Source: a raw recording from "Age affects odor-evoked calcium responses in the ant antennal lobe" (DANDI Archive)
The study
The authors image odour responses in the antennal lobe of living clonal raider ants (Ooceraea biroi), asking whether odour coding differs between young, nurse-like workers (about two weeks old) and older, forager-like workers (about two months old). Ants received five general odorants, two alarm pheromones or paraffin oil solvent; odours were at 3% or 48%.

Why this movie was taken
It is one trial of many, not chosen for what it shows, and may be uneventful. A 15-day-old worker (clonal line B; ie1-DsRed, ObirOrco-QF2, 15xQUAS-GCaMP6s) receives 3% ethanol, a general odorant, triggered from 2.4 to 7.4 s. GCaMP6s reports calcium in Orco-positive olfactory sensory axons in the glomeruli. Right lobe; up is lateral, right is anterior. Top row: mean of 4 planes 25-70 µm deep; bottom: 4 planes 85-130 µm deep. Left: fluorescence, contrast set per row; right: dF/F against the first 3 volumes (dark grey none, brighter a rise, black a fall). 40 two-photon volumes, 1.21 s apart, 0-47.18 s; 0.385 µm per pixel. Only 8 of 33 planes are used. Alignment is in x and y only; depth shifts can mimic signal changes, and bleaching is uncorrected.

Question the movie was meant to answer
Does calcium change in any glomeruli around the ethanol stimulus, and if so where, when and for how long, as distinct from movement or bleaching?

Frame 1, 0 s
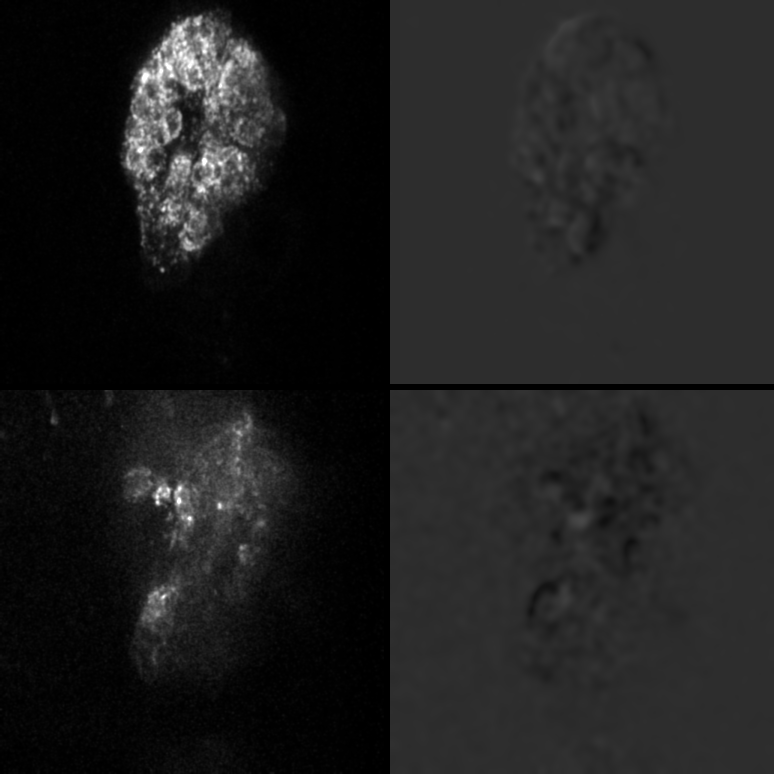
The Orco-positive olfactory sensory neurons are at rest, 2.4 s before ethanol is due. Their cell bodies lie in the antenna, and their axons enter the antennal lobe and end in glomeruli, each generally collecting neurons that express the same receptor. In insects generally, an odorant that opens Orco-containing receptor channels makes these neurons fire, and calcium enters their terminals as they release transmitter onto projection neurons and local interneurons. GCaMP6s reports that presynaptic calcium, so an odour should appear as a rise filling particular glomeruli. The trial asks whether 3% ethanol recruits any.

In the shallower slab, labelled terminals pack rounded glomeruli around a dim core, probably neuropil or tracts with few Orco axons. The deeper slab is sparser, with a few bright compact terminals on the posterior side, a glomerulus further medially and a faint strand laterally that may be an axon bundle. This brightness reflects sensor amount and depth as well as resting calcium, so it does not rank activity.

No glomerulus stands out as active in dF/F, as expected for a volume that contributes to its own baseline. The dark crescent bordering the deep medial glomerulus, with a slightly brighter interior, most likely reflects small tissue displacement.

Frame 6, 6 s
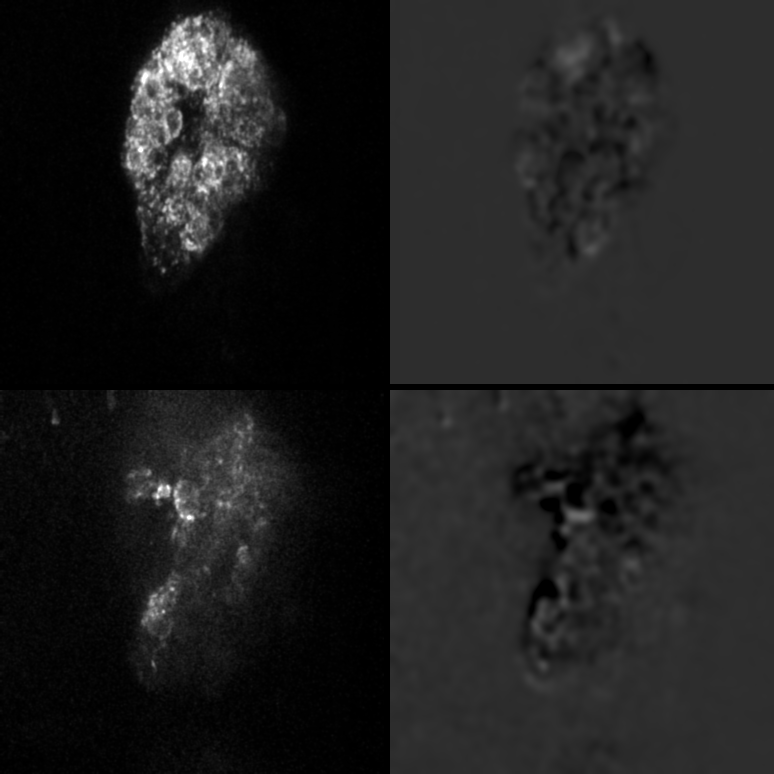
The deep antennal lobe moves abruptly about 3.6 s into the ethanol trigger window, and no sensory axon response can yet be separated from that movement. In the deep slab, the posterior terminals change form, one now outlining a ring-like glomerulus, and a bright punctum anterior to them fades. Dark patches beside bright rims fill dF/F there. Calcium falling in the terminals would dim them in place; a different pattern of terminals instead suggests the brain shifted in depth, perhaps through muscle contraction or haemolymph pumping. The shallow glomeruli still hold their starting outlines, so the movement may have begun partway through this volume, or the deep tissue moved first. Whether ethanol provoked it cannot be told from one event.

Through 5 s the terminals of both slabs show only weak, changing fluctuations, with no prompt odour rise. At 6 s a lateral glomerular region in the shallow slab brightens diffusely by about a fifth, well above its earlier flicker, with a fainter rise medially. The lateral patch is the better candidate for calcium entry, but it arrives with the movement and must outlast it to be convincing.

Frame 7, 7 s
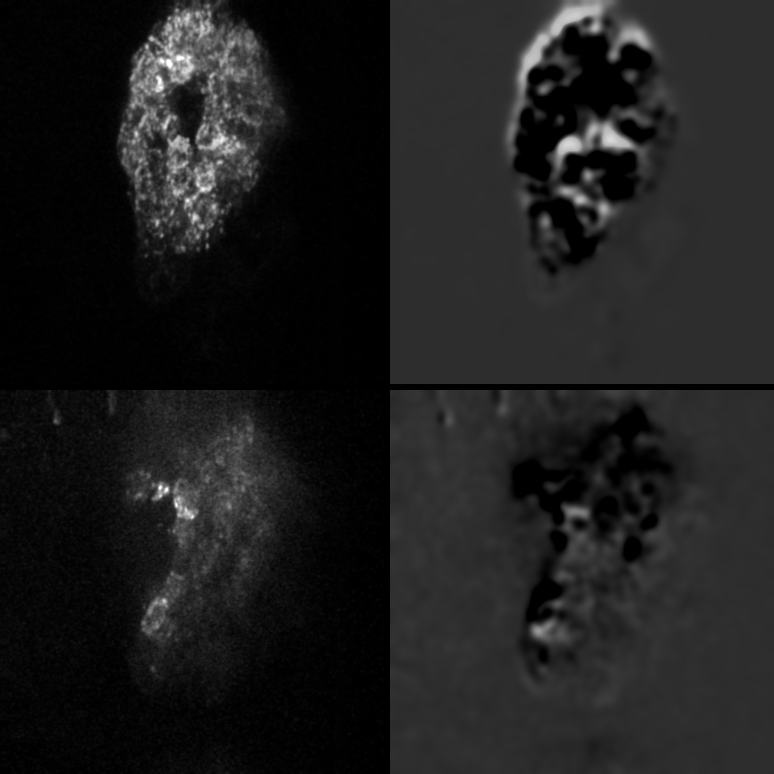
The antennal lobe is still being displaced near the end of the ethanol window, and this movement now overwhelms any calcium signal in the sensory terminals of the shallow slab. Shallow glomeruli sit about 5 µm further laterally, roughly half a glomerular width, and a faint ring-like glomerulus appears beyond the main mass at the medial end, so the tissue has probably shifted in depth too. The dF/F pattern fits this: the lateral-posterior rim and the medial border of the core rise where terminals slid into dim space, beside strong falls where they left. A fall this widespread is unlikely to be odour inhibition.

The deep slab changes again, by about as much as it did at 6 s: its medial glomerulus now shows a clearer ring, and its terminals dim broadly. The shallow slab followed the deep one by about one volume, so the lobe may be tilting or deforming, or the planes sampled the movement at different times.

The lateral candidate from 6 s cannot be followed; its location now reads mostly dark. That leaves it unconfirmed, not disproved.

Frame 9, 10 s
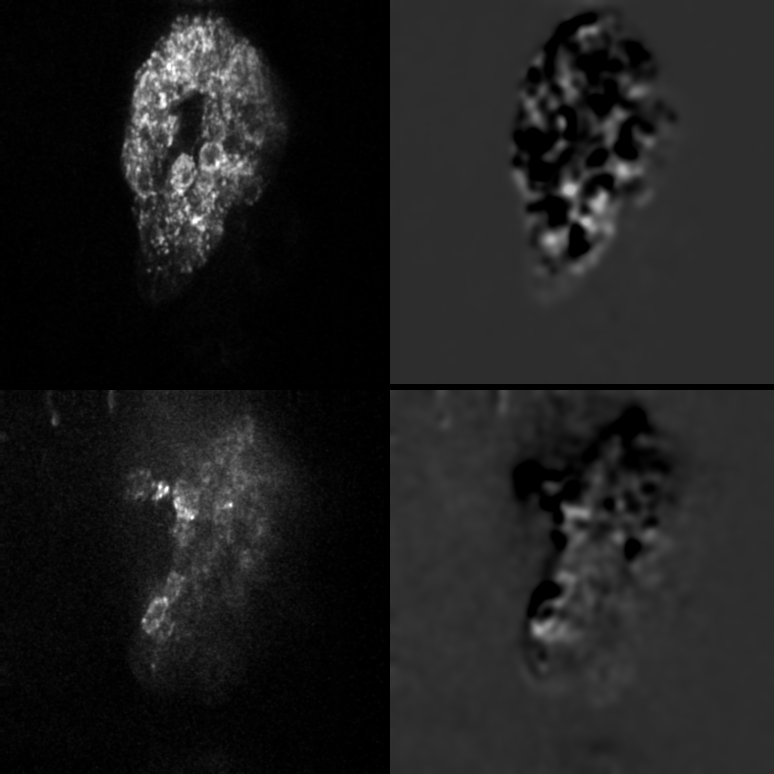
The antennal lobe has largely slid back and settled, but apparently at a different depth, so the sensory axons are still not being compared with their own resting signal. Between 7 and 8 s, around ethanol offset, the shallow glomeruli return medially and the broad bands of rise and fall collapse into a fine mosaic. That mosaic then barely changes to 10 s. Two rounded glomeruli now stand out at the medial border of the core, and the deep slab keeps its altered posterior terminals and medial ring, as expected if the brain has come to rest slightly offset in depth.

Small rises persist among the medial shallow glomeruli, but they sit beside equally steady falls. Slowly decaying calcium could contribute, since GCaMP6s outlasts brief firing, yet displacement is the simpler explanation. The lateral candidate from 6 s has not re-emerged as a diffuse rise, which weakens it, although the depth offset could be hiding a remnant.

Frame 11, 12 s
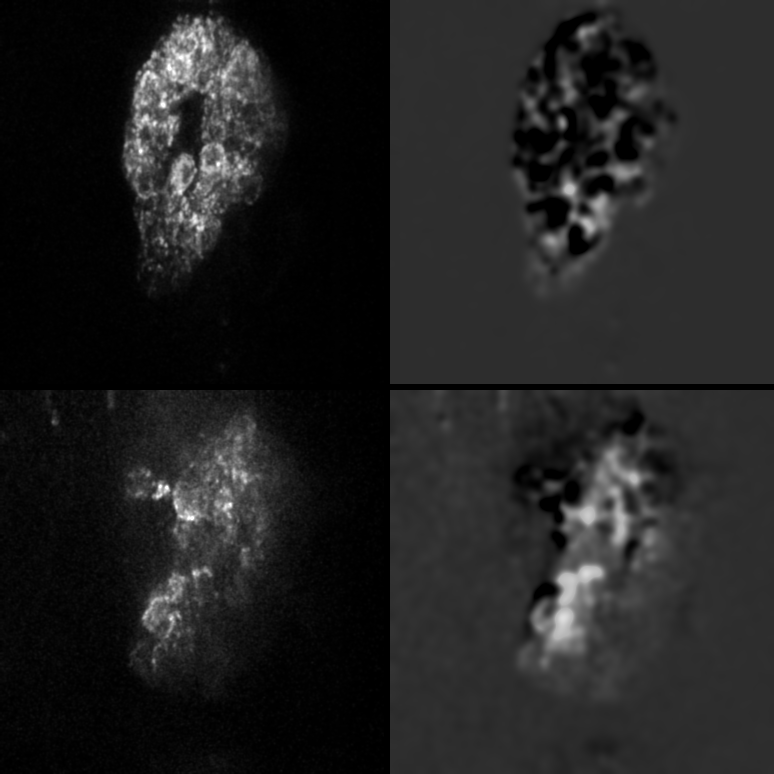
The sensory terminals of the deep slab brighten progressively from 10 to 12 s, starting roughly 3 s after the ethanol trigger ended. The rise begins beside the medial ring-like glomerulus and spreads through the anterior-lateral glomeruli, both of which gain about 40% in 2.4 s, with little accompanying new fall. Calcium entering the terminals would do this and would make dim glomeruli visible, as a delayed or off-type response or as activity unrelated to the odour.

The timing favours calcium. The shallow glomeruli hold almost exactly the same section through these volumes, so the lobe as a whole has stopped jolting while the deep terminals brighten. The medial ring and the rounded outline beside the posterior terminals also keep their places as they brighten. A short row of terminals and fine branching strands, probably axons, emerge around the medial ring, so separate movement of the deep tissue could still contribute. A calcium signal should stay in the same glomeruli if the lobe returns to its starting section; a depth artefact should disappear then.

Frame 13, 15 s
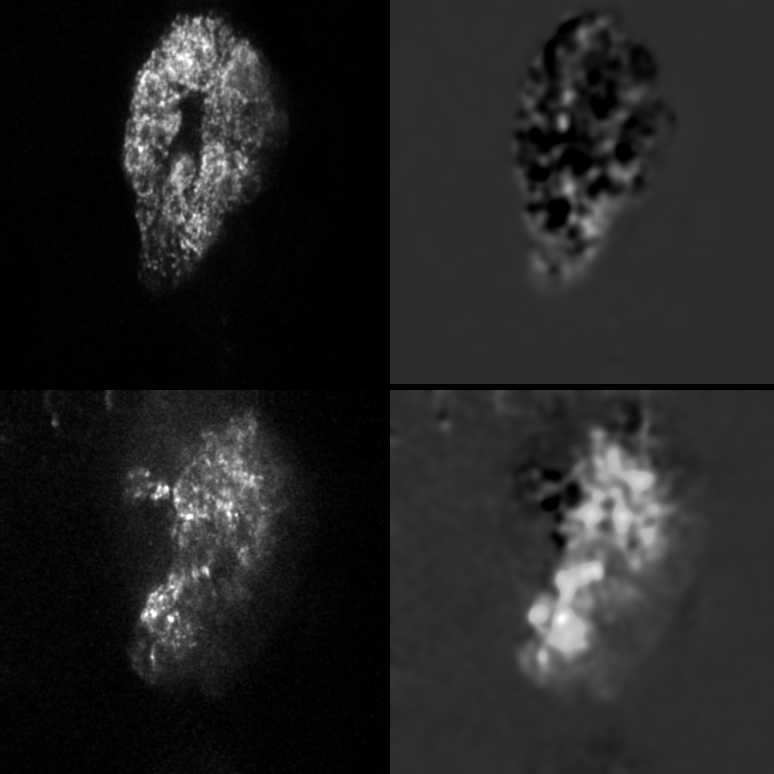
The antennal lobe moves again, largely back toward its starting section, while calcium in the deep sensory terminals probably keeps rising about 7 s after the ethanol trigger ended. Little changes from 12 to 13 s beyond a modest further deep rise; then, within one volume, the deep medial ring gives way to a cluster of bright puncta, and the two rounded shallow glomeruli beside the core lose their crisp rims and look filled. In the honeybee, axons of one class of sensory neurons are mainly restricted to the outer regions of glomeruli [PMC4148592], so a section through the middle could show a ring and one near the surface a filled patch. That change of form is therefore movement.

The movement does not account for the brightness so easily. Shallow outlines and the deep posterior terminals are becoming more like their resting pattern, yet the medial cluster now stands about 70% and the anterior-lateral glomeruli about 50% above rest. A pure depth artefact should shrink as the lobe returns. Local deformation of the deep tissue could still contribute, and the late start leaves no clear link to ethanol.

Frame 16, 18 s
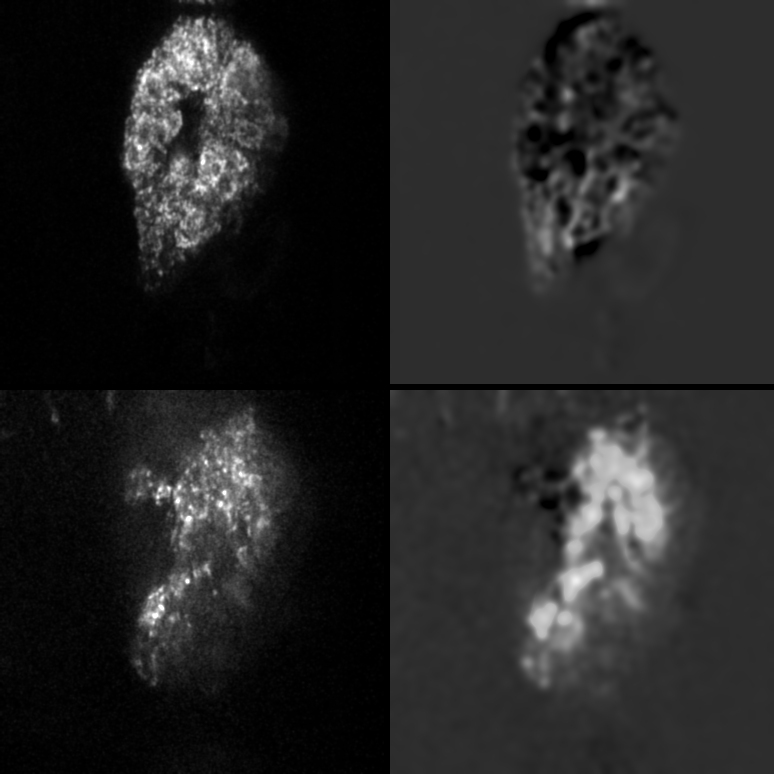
The deep sensory terminals stay bright, and the anterior-lateral glomeruli still strengthen, more than 10 s after the ethanol trigger ended. They climb from about 50% to 70% above rest, with strands, probably axons, running medially from them. A rise still growing this late is unlike a brief odour response, but calcium entering slowly, or continuing activity, could produce it.

Between 15 and 16 s the deep medial cluster loses part of its rise while terminals just posterior to it gain, an exchange between neighbours that fits a small change of section. Over the same volumes the shallow outlines and the deep posterior terminals continue toward their resting pattern, so the lobe is coming back rather than moving into a wholly new position.

At 18 s the shallow slab reorganizes within one volume: medial glomeruli regain clear rims, a sharp fall appears at their anterior edge, and a faint ring-shaped outline emerges beyond it. That is another abrupt displacement, long after the stimulus, so such movements recur without needing ethanol as the immediate trigger. The deep rise survives it.

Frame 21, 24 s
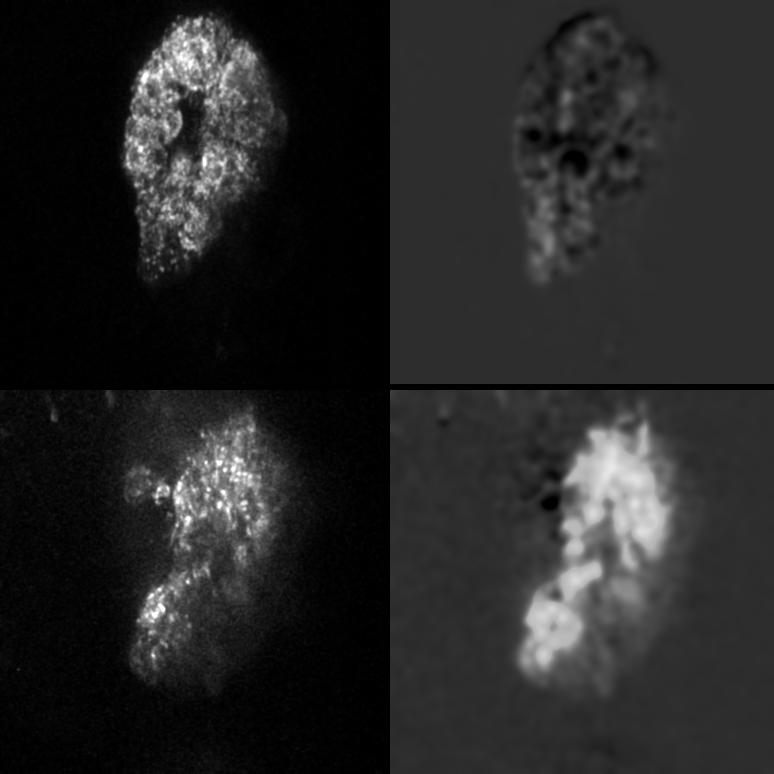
The deep sensory terminals brighten further, about 17 s after the ethanol trigger ended, and slow calcium entry now explains this better than drift. The anterior-lateral glomeruli reach about twice their resting signal and the medial cluster about 1.8 times, filling from a broken ring into a nearly solid glomerulus whose medial end brightens too. Meanwhile the shallow outlines and the deep posterior terminals match their resting form closely, and those posterior terminals are back near their resting brightness. A depth shift large enough to double some glomeruli should have altered these neighbours as well, although local deformation cannot be excluded.

A calcium transient from a 5 s stimulus would usually be declining by now. Firing that continues, slow clearance of calcium or odour, or activity unrelated to ethanol remain possible.

The shallow jolt at 18 s reverses within one volume: the anterior fall and faint outline vanish, and the mosaic weakens. Most shallow glomeruli show no sustained rise. A strip along the posterior-medial edge, overlying the deep medial cluster, is the exception, and probably belongs to the same active region.

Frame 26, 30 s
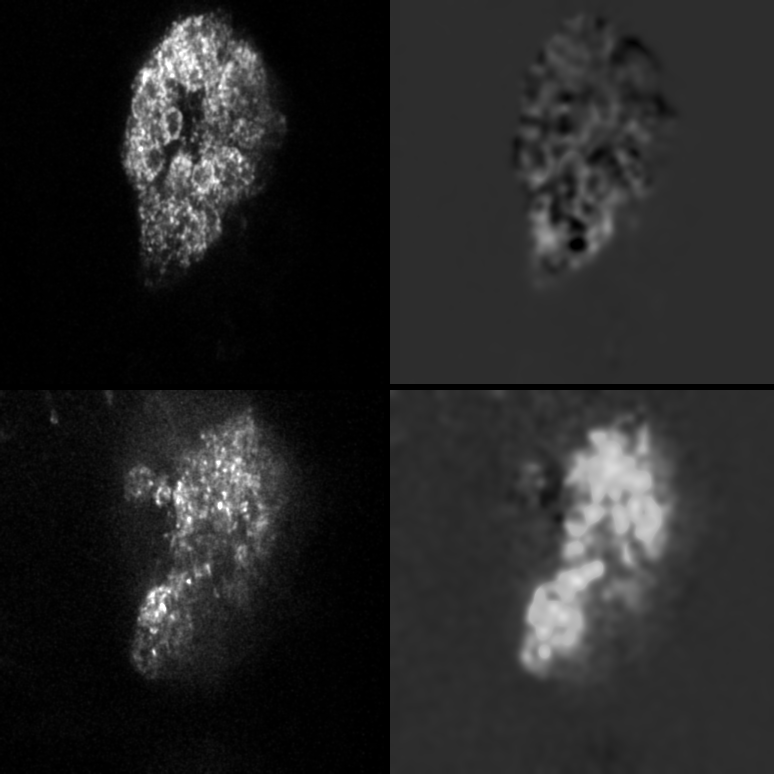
The deep sensory terminals stay bright until 29 s, though those of the anterior-lateral glomeruli have begun to weaken, and then the lobe jolts again at 30 s, about 22 s after the ethanol trigger ended. The anterior-lateral rise loses about a fifth of its height over these 6 s, while the medial cluster holds. The change is easy to miss because dF/F display compresses such large rises. Slow loss of calcium from terminals in an unchanged section would give this, since the shallow mosaic only flickers and the deep posterior terminals keep their resting form.

At 30 s, shallow glomeruli posterior to the core and at its medial border gain crisp, ring-like outlines, while the outlined glomerulus near the medial tip disappears. The persistent fall beside the core vanishes as a new one opens where that glomerulus was. Inhibition would dim terminals in place; this exchange of outlines indicates a new section through the lobe. The deep slab changes less: the posterior fall weakens and the medial cluster shifts slightly, so the movement again affects the two depths unequally and leaves the deep rise intact.

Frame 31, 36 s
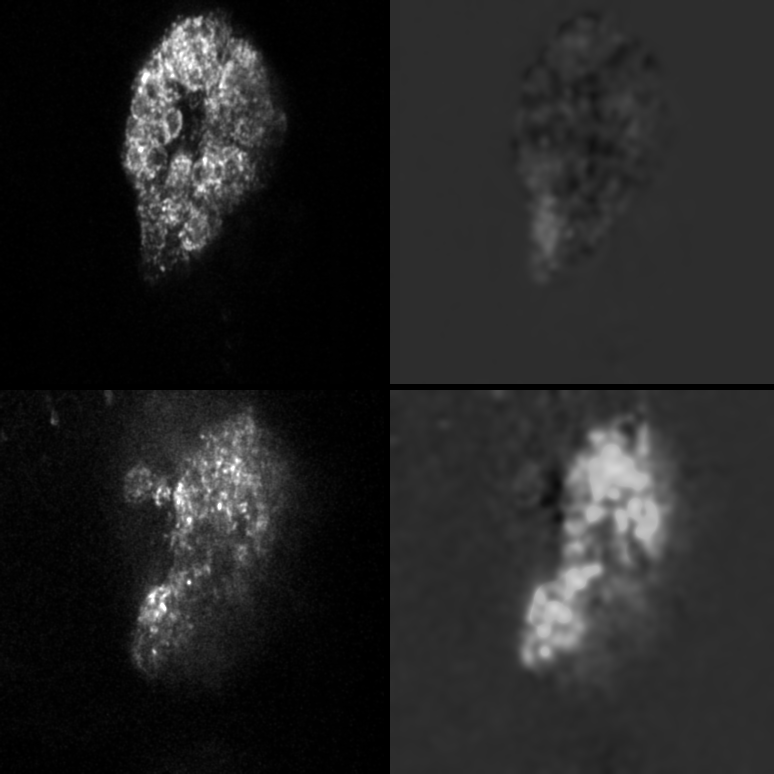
The shallow antennal lobe returns to its starting section between 31 and 33 s, and the deep sensory terminals are still well above their own rest. The outlined shallow glomerulus near the medial tip reappears, the fall there fills in, and the mosaic collapses toward baseline and stays weak. Most of that mosaic was therefore displacement. The deep posterior terminals also have their resting form and roughly their resting brightness, yet the medial and anterior-lateral glomeruli stand about 70% above rest at 36 s. Because nearby landmarks match, sustained calcium is the likelier cause, with local deformation of the tissue as the alternative. The rise has fallen slightly since 30 s, and the medial cluster looks patchier.

The deep slab widens and distorts briefly at 31 s, as the jolt continues, then recovers its form.

No shallow glomerulus elsewhere keeps a strong calcium rise, but the posterior-medial strip above the deep medial cluster remains roughly 60% above rest. It looks faint because its labelling is dim. A brief earlier response in other shallow glomeruli could already have decayed.

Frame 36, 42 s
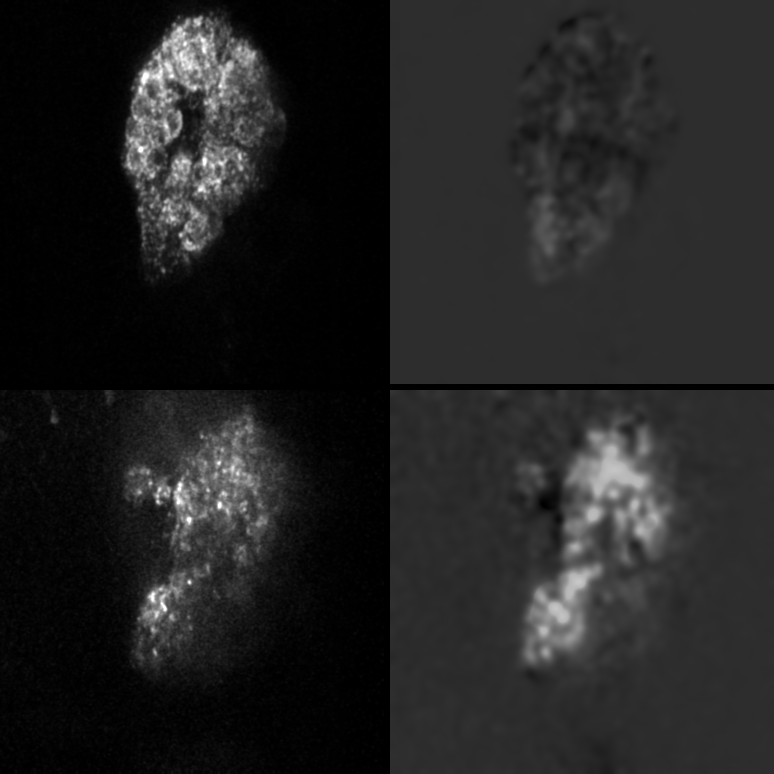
The deep sensory terminals keep losing their rise gradually, more than 30 s after the ethanol trigger ended, while the lobe stays still. The medial and anterior-lateral glomeruli fall from about 70% to about 50% above rest between 36 and 42 s, a little at a time rather than in one step. The same bright puncta remain in place, and both the shallow outlines and the deep posterior terminals match their resting form, so this is not another jolt. Calcium falling in the terminals would dim them within fixed outlines like this. The fall is much slower than a brief GCaMP6s response should be, so calcium entry or clearance in these axons is probably slow. Bleaching may add to the dimming, but the deep posterior terminals nearby have not dimmed alongside them.

The shallow glomeruli keep their form and only flicker near baseline. Their posterior-medial strip also softens, in step with the deep medial cluster below it, and no delayed response appears in the other shallow glomeruli.

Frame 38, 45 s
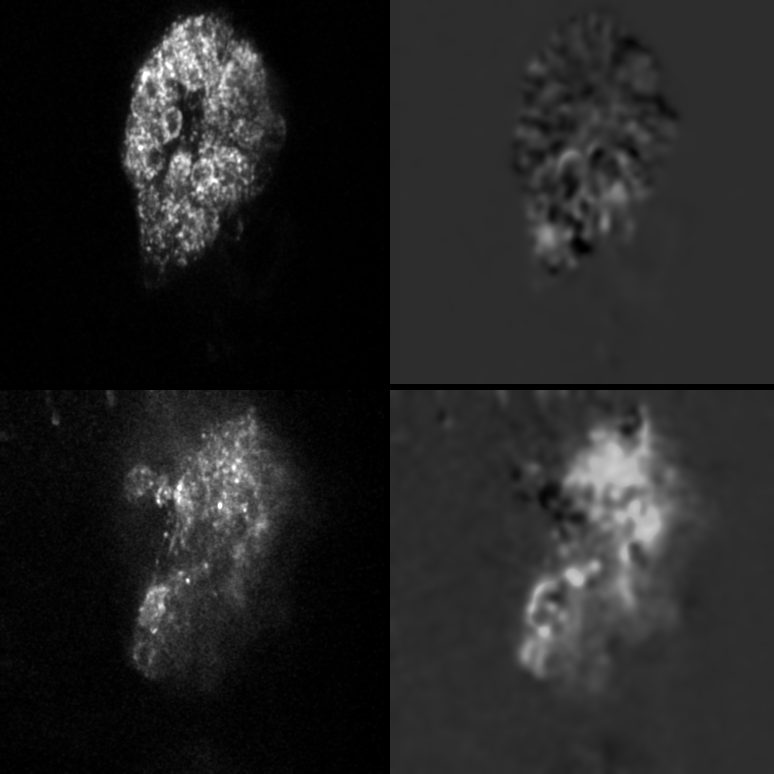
The antennal lobe jolts again between 42 and 44 s, about 36 s after the ethanol trigger ended, and the sensory axons are once more sampled in a different section. In the shallow slab, the outlined glomerulus near the medial tip is replaced by evenly speckled terminals, rings sharpen posterior and medial to the core, and the mosaic of rises and falls returns. The new pattern is almost identical to that of the 30-31 s jolt, so the lobe moves between a near-rest position and a recurrent displaced one, perhaps driven by muscle or haemolymph pumping, without needing odour.

The deep medial cluster opens into a ring with a hollow middle and dims, while the anterior-lateral glomeruli brighten slightly and a strand, probably axons, extends medially from them by 45 s. Firing could brighten terminals but would not rearrange them this way, so renewed calcium entry is not needed for these quick changes. They are small beside the rise itself, which persists through the jolt.

